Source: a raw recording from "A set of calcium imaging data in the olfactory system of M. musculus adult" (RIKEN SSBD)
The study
Two-photon GCaMP imaging of sensory neurons, their axon terminals in glomeruli, and mitral/tufted cells in living adult mice, comparing activity during nasal airflow and during odors at several dilutions.

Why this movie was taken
It is one trial of a concentration series that also includes other acetophenone and guaiacol dilutions and a no-odor blank. The mouse is tracheotomized and artificially sniffed, one cycle per 0.6 s (inferred). GCaMP3 reports calcium in mitral/tufted cells (dendrites in glomeruli, inferred). Odor and dilution, acetophenone 1:900, are inferred from the file label. Stimulus times are not recorded; onset is inferred at about 55 s from sampled trials of the series. Both panels show the same 497 x 24 µm strip, 0.66 µm per displayed pixel. Top: fluorescence, fixed contrast. Bottom: dF/F against the mean of 48-53 s, blurred by 4 µm, detector offset not subtracted: black no change, red +30%, yellow +80%, white +150% or more, blue -25%, cyan -50%. There are 208 frames, 0.106 s apart, each the mean of 3 scans, from 48.0 to 69.8 s of a 73 s recording. Motion and bleaching are not corrected.

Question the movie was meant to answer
Does calcium in different parts of the strip change during this odor trial, and if so where, when and in which direction?

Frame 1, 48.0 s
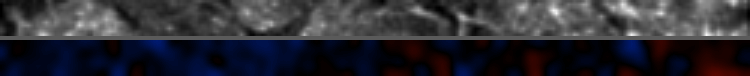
Mitral and tufted cells, the output neurons of the olfactory bulb, each send an apical dendrite into a single glomerulus, where its tuft receives glutamate from sensory axons that all express the same odorant receptor. Calcium enters these dendrites during synaptic drive and spiking, and GCaMP3 reports it with a lag of some tenths of a second. Periglomerular and short-axon interneurons inhibit the tufts, so an odor can excite some glomeruli and push others below their resting activity. Artificial sniffing every 0.6 s also matters, because in other work airflow alone activates sensory neurons, partly by mechanical stimulation [PMC7378796]. Acetophenone, expected near 55 s, will test how the odor changes this airflow-driven background.

At present the tissue is at its pre-odor baseline. Mottled, fluorescent patches are probably dendritic tufts in several glomeruli; thin bright branches among them look like dendrites, and dark gaps are probably vessels or unlabelled cells. Calcium sits about 3-5% below its 48–53 s mean in a large bright tuft at one end, in the dim territory beside it and in a small rounded tuft, and 1-2% above it toward the opposite end. These weak departures could reflect sniff phase, spontaneous activity, small movement or noise; one frame cannot separate them, and no glomerulus shows a strong response.

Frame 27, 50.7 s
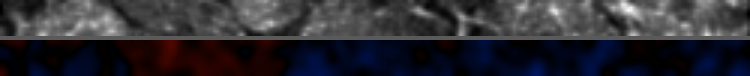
The mitral/tufted tufts are still at rest before the odor, but their calcium already beats with a regular rhythm. The bright end tuft peaks at about 48.2, 48.8, 49.4, 50.0 and 50.6 s, one assumed sniff apart, swinging roughly 10% above and below its mean. The rounded tuft, central territory, branch-rich region and opposite end swing by 5-8%; the dim territory between the bright and rounded tufts barely takes part, by about 2%.

A shared rhythm at the sniff period fits airflow-driven input, which in other work activates sensory neurons without odor, partly through mechanosensation [PMC7378796]. The tufts do not beat quite together: the opposite end runs slightly ahead of the end tuft, and the dim territory is slightly above baseline at 50.7 s as most of the rest falls. The end-to-end difference at 48.0 s was one moment of this offset. Branches and gaps hold their positions, arguing against sideways movement, though small focus shifts could contribute. Any odor response must exceed these swings.

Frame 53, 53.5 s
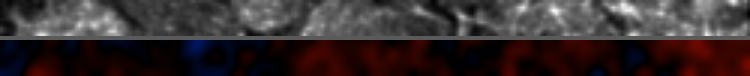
Mitral and tufted cell tufts are still cycling without the odor, and the cycle is tied to the sniff period. Tuft calcium rises along the strip near 51.2, 51.8, 52.3 and 53.0 s and falls below the baseline mean almost everywhere between, repeating every 0.60 s. The end tuft swings about 10% either side of its mean and the other tufts 5-8%; the dim territory swings by only about 2%.

The order within each sniff is consistent. The opposite end leads the bright end tuft by about 65 ms, the branch-rich and central territories lead it by about 45 ms, the rounded tuft moves almost with it, and the dim territory follows by about 55 ms. Glomeruli probably differ in sniff phase through receptor input timing and local inhibition; in other work, inhalation-linked glutamate onto these cells also starts at different times in different glomeruli [PMC8059884]. These lags are shorter than one sample, so only their repetition reveals them. Focus shifts locked to the airflow could still add to the rhythm, but would hardly give each territory its own timing.

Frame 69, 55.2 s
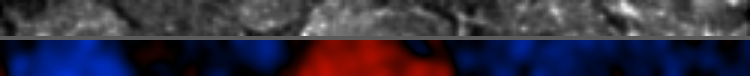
The odor response has probably begun: the central glomerulus breaks away from the sniff rhythm. Until 55.1 s every territory keeps its weak swings, with peaks near 53.6, 54.2 and 54.8 s and a trough at 55.1 s. Between 55.1 and 55.2 s, tuft calcium then jumps by some 20 points, to nearly 20% above baseline, across the glomerulus-like territory between the small rounded tuft and the branch crossing. The bright end tuft lies about 13% below baseline, the rounded tuft and branch-rich region 6-8% below, and the dim territory hardly changes.

Receptors feeding the central glomerulus probably respond to acetophenone, so glutamate drives its mitral and tufted cells. The falls elsewhere are not yet clearly part of the response: a sniff trough was due at this moment, and these lows scarcely exceed the earlier ones. Inhibition or lost airflow drive would show itself only if the next sniff's rise failed to come. Structures hold their positions, so sideways movement explains the central rise poorly, but its persistence beyond one sample is untested.

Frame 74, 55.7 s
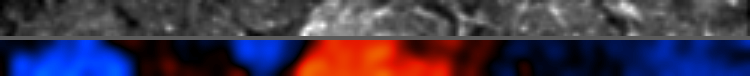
Opposing responses are now clear. Tuft calcium in the central glomerulus climbs to roughly 35-40% above baseline by 55.3-55.4 s, sags to about 20% at 55.6 s, then jumps again at 55.7 s. A fast rise, slower decline and renewed rise fit acetophenone-driven glutamate arriving in sniff-timed packets, with GCaMP3 decay bridging the gaps, though one repeat cannot establish the rhythm.

The bright end tuft instead keeps sinking, to about 20-25% below baseline, and the rounded tuft to about 15%; the sniff peak due near 55.4 s never comes. The opposite end sinks to about 12%. The end tuft also falls at this time in the no-odor trial of this strip, but less steeply, so a change of airflow may supply part of the drop. Inhibition from periglomerular and short-axon cells could add to it, though in other work suppressed mitral and tufted calcium nearly always goes with less glutamate input [PMC8059884].

The dim territory stays slightly above baseline. The region beyond the crossing also misses its sniff peak near 55.3 s, so it is briefly held down, while the crossing dendrites begin a steady rise to about 7%.

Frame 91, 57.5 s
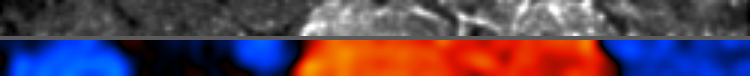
A second odor-excited territory has joined the first, about a sniff and a half later. Tufts beyond the branch crossing, near or slightly below baseline at 55.7 s, gain calcium from about 56.0 s and reach roughly 25-35% by 56.6-57.5 s, resolving bright dendrites up to a sharp dark border. The crossing dendrites had begun to rise earlier and climb steadily beside them. Because this territory lost its sniff peak just before it rose, early inhibition or an early loss of airflow drive probably held it back; lower receptor sensitivity is another explanation.

The central glomerulus swings between about 25% and 60% above baseline. It dips at 56.7 s while the newcomer stays high, then peaks at 57.1 s as the newcomer sags, so the two now peak at different times in the sniff.

The end tuft, about 25% low, and the rounded tuft stay suppressed over about three sniffs and almost stop following the airflow. In the no-odor trial they fall about half as far and keep cycling, so the odor probably deepens the loss and removes the rhythm. Beyond the newcomer's border, the opposite end also remains some 12-19% low, fluctuating, although it rises without odor. The dim territory hovers near baseline.

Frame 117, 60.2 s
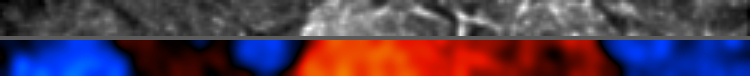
The odor response has become a sustained, sniff-paced state, but the second territory is starting to fade. Comparing matching moments of successive sniffs removes most of the rhythm. The central glomerulus returns to similar levels (about 45% at 58.4 s and 40% at 60.2 s), whereas peaks beyond the branch crossing fall from about 33% at 58.0 s to 24% at 59.8 s, with one interior patch nearly back to baseline by 60.2 s. Receptor adaptation or growing local inhibition probably weakens their drive; persistent central excitation argues against the odor having simply ended.

The two territories alternate: central calcium peaks near 60% at 58.8 s while the second is low, and bottoms near 35% at 58.0 and 59.8 s while the second is high. Before the odor they rose together in each sniff. The odor has therefore changed not only how strongly these glomeruli fire but when, presumably because their sensory input or inhibition now arrives at different times.

The end tuft, rounded tuft and opposite end stay suppressed with little modulation, now about five seconds, so inhibition or lost airflow drive is tonic. The dim territory only flickers around baseline.

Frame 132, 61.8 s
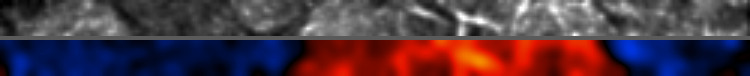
The odor's grip on the bulb is probably loosening, about six seconds after the inferred onset. Until 61.2 s the tufts keep their alternating rhythm: the central glomerulus peaks near 55% above baseline at 60.6 and 61.2 s, one assumed sniff apart, while the second territory is higher at 60.4 and 61.0 s. Central calcium then slides to about 20% by 61.8 s, below its earlier troughs and without the rise expected at that phase, as if a packet of glutamate failed to arrive.

Suppression lifts too. The end tuft leaves its level of about 24% below baseline at 61.3 s, makes a first partial sniff swing, and stands about 8% below by 61.8 s; the rounded tuft and opposite end recover partly. The end tuft recovers at about this time in the no-odor trial as well, so a return of normal airflow probably contributes, together with odor removal and relaxing inhibition.

The crossing dendrites instead strengthen to about 40%, locally over 50%, and the tufts beyond them stop dipping between sniffs and hold near 20%. They may be briefly released from inhibition as the odor goes. The dim territory slips about 5% below baseline.

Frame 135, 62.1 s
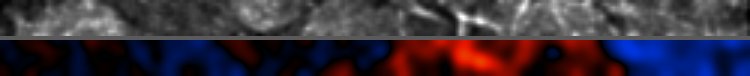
The central glomerulus has lost its odor drive: its tuft calcium slides from about 20% above baseline to roughly baseline by 62.1 s, without a sniff-timed rebound. That steady fall fits residual calcium clearing after glutamate input stops, and strengthens the case for odor removal near 61.3-61.5 s.

The bright end tuft crosses above baseline by 61.9 s, reaches about 7% at 62.0 s and slips back; the rounded tuft does much the same, more weakly. This second swing, larger than the first partial one, suggests that airflow is driving these cells again, though two swings cannot prove it.

Tufts beyond the branch crossing now decline too, one patch reaching baseline, while the crossing dendrites fall from about 40% to 25%. Their late strengthening was therefore short-lived; it could be a brief release from inhibition or a last sniff peak. The opposite end rises to about 5% below baseline and sinks again to about 12% by 62.1 s, so it too follows a sniff while remaining suppressed.

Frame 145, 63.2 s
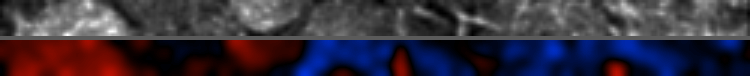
The airflow rhythm has probably returned to the tufts that were silenced during the odor. Calcium in the bright end tuft dips at 62.3 s, reaches about 13% above baseline at 62.5 s, drops below it by 62.8 s and rises to about 15% at 63.2 s. With the swing near 62.0 s, that makes three peaks about one assumed sniff apart, which supports restored airflow drive. The rounded tuft follows all three, more weakly.

The odor-excited tufts do the opposite. The central glomerulus crosses below baseline by about 62.6 s and drifts to some 5-10% below by 63.2 s with little rhythm. The second territory loses its excess in steps, crossing below baseline at 62.7 s. Lingering local inhibition, or sensory terminals depressed after strong release, could cause this undershoot.

The opposite end remains low but fluctuates, so its dip at 62.1 s was probably a sniff trough on residual suppression. A thin process inside the central territory, which rose to about 60% during the odor, stays elevated and decays slowly, so its calcium clears later than its neighbours'. The small elevated spot beside the far dark gap shows no such odor response and could reflect a slight tissue shift.

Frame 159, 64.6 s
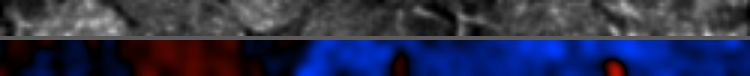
The bulb is moving into an after-odor state in which airflow again paces the once-suppressed tufts while the odor-excited ones sink. Calcium in the bright end tuft peaks at about 15% above baseline near 63.2, 63.7 and 64.3 s and returns just below baseline at 63.5, 64.1 and 64.6 s, matching the assumed sniff and confirming restored drive. The rounded tuft mostly follows. The dim territory climbs slowly, from about baseline to 5-10% above it, and is not low when the end tuft is low at 63.5 and 64.6 s.

The central glomerulus goes on falling, its core from about 9% to 16% below baseline, with little rhythm. This loss grows over seconds after the excitation has gone, so it is a developing depression and not just calcium clearance. The second territory also deepens, but swings between about 6% and 15% low, lowest in the end tuft's troughs. Some airflow input therefore probably still arrives, damped by lingering inhibition or reduced sensory release. Bleaching alone cannot explain losses confined to these regions. The opposite end partly recovers, coming within 2-4% of baseline at 63.7 and 64.3 s.

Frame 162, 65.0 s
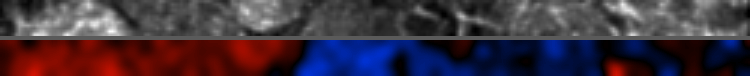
One sniff of airflow drive has probably just swept the bulb, recruiting every territory except the central glomerulus. Calcium at the opposite end begins to recover by 64.7 s and reaches roughly baseline by 64.9 s. The bright end tuft is still near baseline at 64.7 s, then climbs to about 16% above it by 65.0 s, and the rounded tuft follows to about 11%. This peak comes one assumed sniff after the one near 64.4 s, and the opposite end's slight lead repeats the order seen before the odor.

The second territory climbs from about 15% to 6% below baseline, so its depression is not fixed and airflow input still reaches it. The central core stays about 15% low beside these rising neighbours. Its block is therefore probably local: lingering inhibition, or depressed release from its own sensory axons. A focus shift would hardly spare one glomerulus so sharply.

The dim territory rises with the end tuft here to about 11%, on top of its slow climb, so a later phase is not evident in this sniff.

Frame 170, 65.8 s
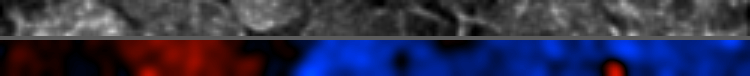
Airflow is now pacing these tufts in a repeatable order, with glomeruli firing at different points in each sniff. The bright end tuft falls from its 65.0 s peak to just below baseline by 65.3 s, regains about 16% by 65.6 s and is back near baseline at 65.8 s; the rounded tuft follows. Both troughs and both peaks are about one assumed sniff apart. The opposite end recovers by 65.4 s and is already falling at 65.7 s, while the end tuft is still high, so its slight lead recurs.

The dim territory is weakest, about 6%, at 65.4-65.6 s and strongest, some 10-13%, as its neighbours empty at 65.3 and 65.8 s. It therefore probably fills later than they do, although its swing is small and at 65.0 s its rise overlapped theirs. Receptor input timing and local inhibition probably set these delays, and a shared focus shift would not easily produce opposite changes.

The second territory swings between about 5% and 15% below baseline, while the central core stays 15-20% low with little rhythm, so its local depression outlasts several sniffs.

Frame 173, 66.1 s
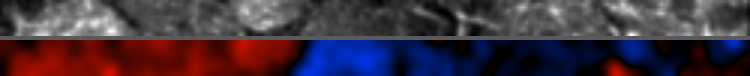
Another airflow-driven wave has reached the tufts on schedule, and the second territory now follows it more closely. Calcium at the opposite end starts recovering by 65.9 s, while the bright end tuft is still near baseline, and reaches roughly baseline by 66.0 s. The end tuft then climbs to about 15% above baseline by 66.1 s, one assumed sniff after its peak near 65.5 s; the rounded tuft rises mainly in the last step. The opposite end's lead thus recurs, supporting a fixed order of sniff phases.

The second territory climbs from about 13% below baseline to within 5%, with patches at baseline. It comes closer than at the 65.0 s peak, so its post-odor depression is probably lifting, although one sniff could simply be stronger. The central core stays 15-20% low, apparently still held by local inhibition or reduced sensory release.

The dim territory remains elevated throughout without a clear trough, so its late phase is less distinct here.

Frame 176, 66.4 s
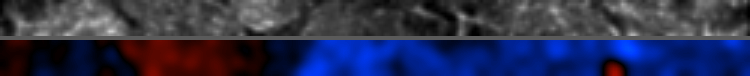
The tufts are now emptying after that airflow wave, in the order in which they filled. Calcium at the opposite end and in the second territory is already falling at 66.2 s, while the bright end tuft still holds about 13% above baseline. The end tuft drops mainly by 66.3 s and is just below baseline at 66.4 s, about one assumed sniff after its trough near 65.9 s. The rounded tuft declines to near baseline over the same steps. Probably glutamate release pauses between sniffs, and calcium clearance plus GCaMP3 decay shape the fall.

The dim territory loses little and stays about 10-12% high as its neighbours empty, so its late phase is clearer than it looked at 66.1 s.

The second territory sinks back to about 13% below baseline. Its near-recovery at 66.1 s was therefore largely a sniff peak, but this trough is slightly shallower than the one at 65.3 s, so a slow lift of the depression may lie beneath the rhythm. The central core remains 15-20% low, still barely following airflow.

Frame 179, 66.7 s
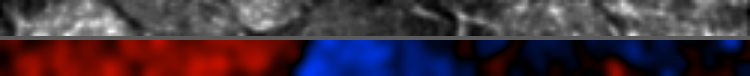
Another airflow packet has probably refilled the tufts, and the second territory now gets closer to its pre-odor calcium than in earlier sniffs. The opposite end leads again, already rising at 66.5 s while the bright end tuft is still at baseline, and reaching baseline at 66.6 s. The end tuft climbs to about 10% at 66.6 s and 15% at 66.7 s, one assumed sniff after its 66.1 s peak. The rounded tuft climbs with it.

The second territory goes from about 13% below baseline to within a few percent, with some dendrites slightly above. Its sniff peaks have moved from about 5% low at 65.0 s to about baseline now, and its troughs have become a little shallower: slow relief of inhibition or restored sensory release probably lies under the rhythm.

The central core stays 15-20% low beside its active neighbours, so its depression remains local. The dim territory, already elevated, gains calcium together with the end tuft, from about 10% to 18%, its clearest sniff-timed rise so far, added to a slow climb that began after the odor.

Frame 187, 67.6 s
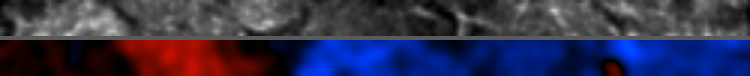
Airflow drives one full cycle through the tufts here. The bright end tuft empties from its 66.7 s peak to about 5% below baseline by 67.1 s, refills to roughly 15% above it near 67.4 s, one assumed sniff after the last peak, and is near baseline again by 67.6 s. The rounded tuft follows.

The dim territory fills with them to about 20% near 67.4 s but keeps its calcium longest, still some 18% high at 67.6 s while both neighbours empty. A slower decay or a slightly later input, from its own receptors or delayed inhibition, would give this lag.

The second territory again peaks at about baseline, and its troughs move from about 13% low at 67.1 s to 10% low at 67.6 s. Peaks and troughs have both risen since 65 s, so the depression is lifting slowly beneath the rhythm, though its mean is still below the pre-odor level. The opposite end cycles with it, a little lower.

The central core stays 15-20% low, barely modulated, so local inhibition or weakened sensory release still seems to block its airflow drive.

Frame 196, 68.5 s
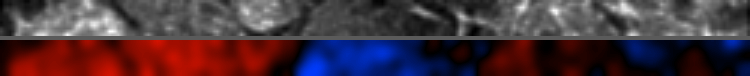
Airflow probably drives two more sniff cycles here, and the second territory now briefly exceeds its pre-odor calcium. Its tufts climb from about 10% below baseline at 67.6 s to 5% above by 67.9 s, sink to about 10% low at 68.2 s and are again about 5% above baseline at 68.4-68.5 s. Its peaks are still growing and its troughs are no deeper, so the depression goes on lifting, through fading inhibition or restored sensory release.

The order also holds. The second territory and opposite end are nearly full at 67.8 s, while the bright end tuft is still halfway up, and are the first to fall. The end tuft peaks at about 15% near 68.0 and 68.5 s, one assumed sniff apart. The dim territory peaks near 68.0 s and keeps over 10% when its neighbours empty.

The central glomerulus stays 15-20% low at its core; its margin toward the branch crossing follows the rhythm more, perhaps because neighbouring dendrites contribute there. Its local depression has therefore outlasted the second territory's.

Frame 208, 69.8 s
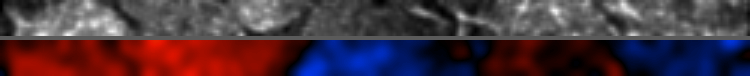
Airflow drives two more sniff cycles, and the bulb ends the movie without returning to its pre-odor state. The bright end tuft empties to just below baseline at 68.9 and 69.5 s and refills to about 15% above it near 69.2 and 69.7 s. The opposite end recovers by 69.0 and 69.6 s, before those peaks, and is already falling at 69.8 s, so the order of sniff phases holds.

The second territory now swings from about 6% below to 7-10% above baseline; its peaks are still growing and its troughs still becoming shallower, so its recovery continues to the end, by now almost back to its pre-odor swing.

The dim territory never empties, holding some 10-24%, and the end tuft's troughs reach only baseline, against 10% below before the odor. Calcium there is thus higher on average than before the odor, perhaps through rebound after inhibition, though slow focus drift could contribute.

The central core, most strongly excited by the odor, remains about 15% low some eight seconds after its drive collapsed, with only a faint sniff rhythm. Lasting inhibition or depressed sensory release could explain this; calcium in its sensory terminals would separate them.

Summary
Mitral and tufted cells collect receptor-specific glutamate in their glomerular tufts, while periglomerular and short-axon cells inhibit them; GCaMP3 reports the resulting calcium with some lag. From 48 to 55 s, most tufts swung about 5-10% either side of baseline every 0.60 s, paced by artificial sniffs in a fixed order. At 55.1-55.2 s the central glomerulus jumped up; from 55.3 s the end tuft, rounded tuft, second territory and opposite end missed their next sniff peak and sank. The second territory, beyond the branch crossing, then rose from 56.0 s. Central excitation peaked near 60%, the second territory's near 30%. Both followed the sniff period, but now in alternation although they had peaked together before; the end tuft stayed about 25% low with little rhythm. From 61.2 to 62.1 s central calcium collapsed and suppression lifted, probably because the odor ended. Roles then reversed: the end and rounded tufts resumed sniff-paced peaks of 10-15%, the dim territory climbed slowly, and both excited territories fell below baseline. The second territory's peaks regained baseline near 67 s and were still growing at the end. The central core was still about 15% low at 69.8 s.

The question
Yes: calcium changed differently along the strip. It rose in the central glomerulus from about 55.1 s and in the second territory from 56 s, and fell in the end tuft, rounded tuft and, more weakly, the opposite end. The dim territory barely changed until after the odor. The 57.5 s frame shows both directions with sharp boundaries; 63.2 s shows the reversal, and 66.4 and 69.8 s the lasting central deficit. The no-odor trial of the same strip limits what belongs to acetophenone. There the central and second territories only dip slightly, so their excitation is odor-specific. The end and rounded tufts, however, also fall by about 14% and 10% for the same seconds, probably from a change of airflow, while still cycling; the odor adds the deeper fall, the loss of rhythm, and the drop at the opposite end, which rises without odor. Stimulus times are inferred, this is one trial of each kind, and focus drift and bleaching are uncorrected, though sideways shifts stay within about 0.3 µm. Unsubtracted detector offset makes the percentages minimum estimates.

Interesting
1. The most excited glomerulus stayed depressed about eight seconds after its drive collapsed, while the second territory largely recovered. Guaiacol 1:900 excites the end and rounded tufts instead, and those are then the ones left about 8-14% low, so depression follows excitation and is not a fixed defect of one place; at acetophenone 1:100, however, central excitation outlasts the odor by several seconds with only a slight undershoot. Local inhibition may linger, or sensory release may be depressed. I am confident of the difference, unsure of the cause. Imaging calcium and glutamate release from sensory terminals, with GABA receptor block, would separate these.

2. Glomeruli kept a fixed order in the airflow rhythm: the opposite end led the end tuft by about 60-80 ms and the dim territory tended to lag, before and after the odor and in the no-odor trial. The odor moved the two excited territories from nearly simultaneous to nearly opposite peaks. Receptor input timing or inhibition could set both. I am fairly sure of the order and shift, but there is no sniff record. Logging airflow, changing its rate and stopping it would test this and focus artefacts.

3. The second territory responded almost a second after the first. At acetophenone 1:100 the delay is about as long, so low sensitivity alone explains it poorly. It missed a sniff peak just before rising, in both trials, which suggests an early suppression. Suppression here need not be lateral inhibition: in other work, suppressed calcium in these cells nearly always accompanied reduced glutamate input [PMC8059884]. Glutamate imaging in this territory would decide.

